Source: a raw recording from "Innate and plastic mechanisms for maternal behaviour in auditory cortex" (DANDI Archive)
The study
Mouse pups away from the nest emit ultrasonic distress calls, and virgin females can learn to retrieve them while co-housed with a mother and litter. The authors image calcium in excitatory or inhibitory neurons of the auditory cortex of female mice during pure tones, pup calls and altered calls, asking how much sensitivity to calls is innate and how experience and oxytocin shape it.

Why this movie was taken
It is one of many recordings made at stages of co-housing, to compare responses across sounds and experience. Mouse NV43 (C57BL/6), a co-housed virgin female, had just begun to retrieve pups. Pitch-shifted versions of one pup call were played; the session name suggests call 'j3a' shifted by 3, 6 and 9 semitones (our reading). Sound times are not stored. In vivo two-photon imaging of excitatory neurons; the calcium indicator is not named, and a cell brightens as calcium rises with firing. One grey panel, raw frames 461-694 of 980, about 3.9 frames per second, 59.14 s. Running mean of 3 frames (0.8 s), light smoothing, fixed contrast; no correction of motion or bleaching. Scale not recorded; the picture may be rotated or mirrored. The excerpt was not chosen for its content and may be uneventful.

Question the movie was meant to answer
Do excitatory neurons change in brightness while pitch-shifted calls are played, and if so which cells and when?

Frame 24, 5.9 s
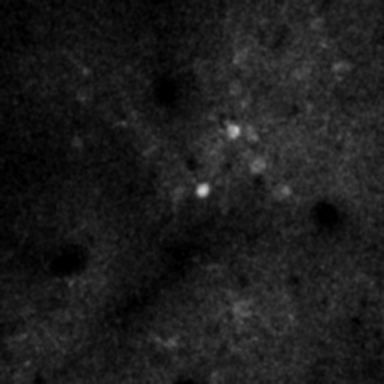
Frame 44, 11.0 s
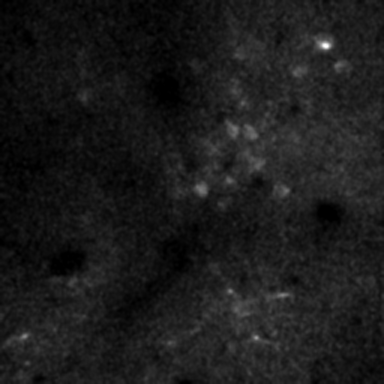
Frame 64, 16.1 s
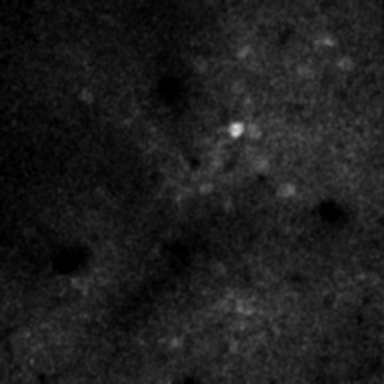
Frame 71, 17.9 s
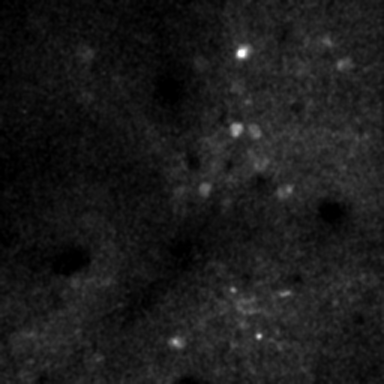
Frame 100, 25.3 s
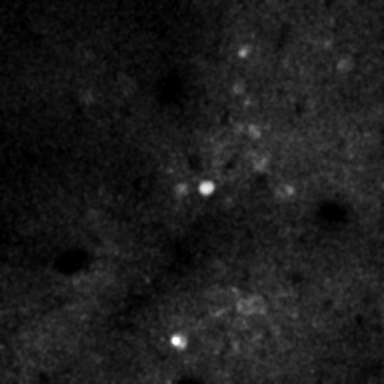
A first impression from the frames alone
Neuropil keeps a ten-second rhythm while its one strongly locked soma drops out in the last two rounds. The upper neuropil crests near 6.1, 16.4, 26.4, 36.6, 47.1 and 57.1 s. The left member of the pair fires with the first four, most strongly near 16.4 s, and barely lifts at 47.1 and 57.1 s, although the touching partner stays level. Population input and this cell's output therefore come apart. If the cycle is the trial schedule (inference), the variation could be preference among pitch shifts, adaptation, a change in inhibition or a state shift; the last two neuropil crests are also weaker. The drop-out coincides roughly with the period when the right-of-centre neuron starts bursting, so a state change is a live option.

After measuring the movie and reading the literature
One cell's uneven replies may reflect call pitch
A mouse hearing-cortex cell that replied about every ten seconds replied only weakly the last two times; its surroundings weakened too, and every third reply was the weakest of its three in both runs of this mouse, which hints that one of three sounds drives this patch less, although no sound log exists to test it.

The first reader saw a neuron follow a ten-second rhythm for four rounds, then fall away while the neuropil carried on. No sound log exists, so the test that would settle the cause cannot be run.

The fading is real. The cell responded in all six rounds, with 2.14, 3.12, 1.47, 2.05, 0.48 and 0.22 dF/F. Focus, baseline and clipping do not explain it. The touching partner was never locked in this movie.

The rhythm is very probably the sound schedule: 40 frames, with the same phase from recording start in two runs of this mouse, 12 of 12 rounds. The locked neuropil lies mainly in the dim upper-left field; the right-hand neuropil crests most strongly off-cycle.

The claim that input and output come apart is weak. Neuropil also shrinks, and across twelve rounds cell and neuropil rise and fall together (r=0.72 to 0.86). Predicted from the other ten rounds, the last two are not outliers in linear fits; in log fits they are borderline (p=0.05 to 0.07, except one at 0.64). A soma varying more than its neuropil is known from visual cortex.

Much of the variation may follow a three-trial cycle. The third of each triplet is this cell's weakest in 4 of 4 triplets, however amplitude is measured. With pixels chosen on other trials, it is weakest in 6 of 6 triplets of three pitch-shift runs in two mice. The session name lists three shifts, so a fixed rotation with one weak sound is a natural reading. What is seen is the cycle; that it is pitch is inferred.

Several results count against it. It was found after looking. The cell alone is not significant (p=0.096). In the second mouse the locked signal does not exceed the largest sham phase, and only 4 of 6 foci follow in both triplets. A faint prototype-call run shows the same order in 2 of 2 triplets, while a third pitch run, without locking, shows it in 0 of 2. Round five is unexplained: its class is usually strong. Shared gain, adaptation or blocked order remain possible.

Could processing have produced it? The three-frame running mean blurs 0.8 s and cannot create a 10 s or 31 s cycle; registration was done and a two-photon section has no projection. The excerpt matters more: six rounds per movie make two low rounds at the end easy to read as a trend (1 in 15 by chance). Clipping affects one companion round, only lowering its strong value.

The source paper could not be opened. This is a real fading with a probably ordinary cause, of modest interest.

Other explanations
Shared gain or arousal fluctuation: about 25% as main cause, and likely for round 5. For: cell and neuropil covary; response tends to rise with frame-to-frame motion (rho 0.55, p=0.06). Against: predicts no three-trial cycle.
Adaptation over the session: about 10%. For: rho -0.89, p=0.02 in the main run. Against: rho -0.31, p=0.54 in the companion run, where dips recover.
State change or inhibition linked to the bursting right-of-centre neuron: about 8%. For: its pre-sound level against response, rho -0.60, p=0.04, one of several tests. Against: companion rounds of 1338 and 1645 follow that neuron's bursts.
Blocked order of sounds with a change before round 5: about 10%. Three sounds and 24 cycles allow blocks of eight under one numbering. Not excluded; the dips elsewhere argue against it.
True input-output decoupling in the last two rounds: about 10%. For: log fit p=0.056 and 0.070, gain pair rank 3 of 66. Against: no linear fit supports it; neuropil shrinks too; two events only.
Focus drift or registration error: under 5%. Neuropil spill-over as source of the cell's signal: under 3%; the cell rises far more than its ring, and the difference image shows a soma.
The figures are rough; rivals may combine.

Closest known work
NEAREST: PMC5519560 (opened at passages): in mouse V1, neuropil responses are more reliable than neighbouring somata, and the cell/neuropil ratio depends on contrast and brain state. Same: a soma varies more than its neuropil. Different: vision, many cells, known stimuli. Left as new: only one auditory cell, plus a possible three-trial cycle in pitch-shift runs.
PMC12685297 (opened at passages): mouse auditory cortex; repeats of one sound recruit different ensembles, with trial-by-trial variability and stimulus-specific adaptation. Different: holographic stimulation, no pup calls.
PMC4073926 (opened at passages): rat A1 neurons respond selectively to subsets of ultrasonic calls. Different: rat, electrodes, tempo or reversal rather than pitch.
PMC4534383 (abstract only): multiplicative gain and additive offset explain shared variability in visual cortex.
PMC8387235 (opened at passages): virgin auditory cortex responses to pup calls grow up to retrieval onset. No result on pitch-shifted pup calls was found in the searches made.

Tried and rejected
A check failed on an unsupported argument and gave only frame counts. A 10 s rhythm in the upper-right neuropil: not supported in the main run. One-way state switch: no recurrence in the companion run. Cycles of 2, 4 and 5 trials: no pattern in the joint test; 6 not significant in NV43 (p=0.24). Whole-frame averages in NV50, NV115 and NV103 were too noisy; a first split-half test in NV50 was only suggestive (third lowest in 19 and 18 of 40 foci, chance 13), and the leave-one-trial-out test replaced it. Focus loss: rejected. Linear decoupling: rejected; log decoupling: borderline.

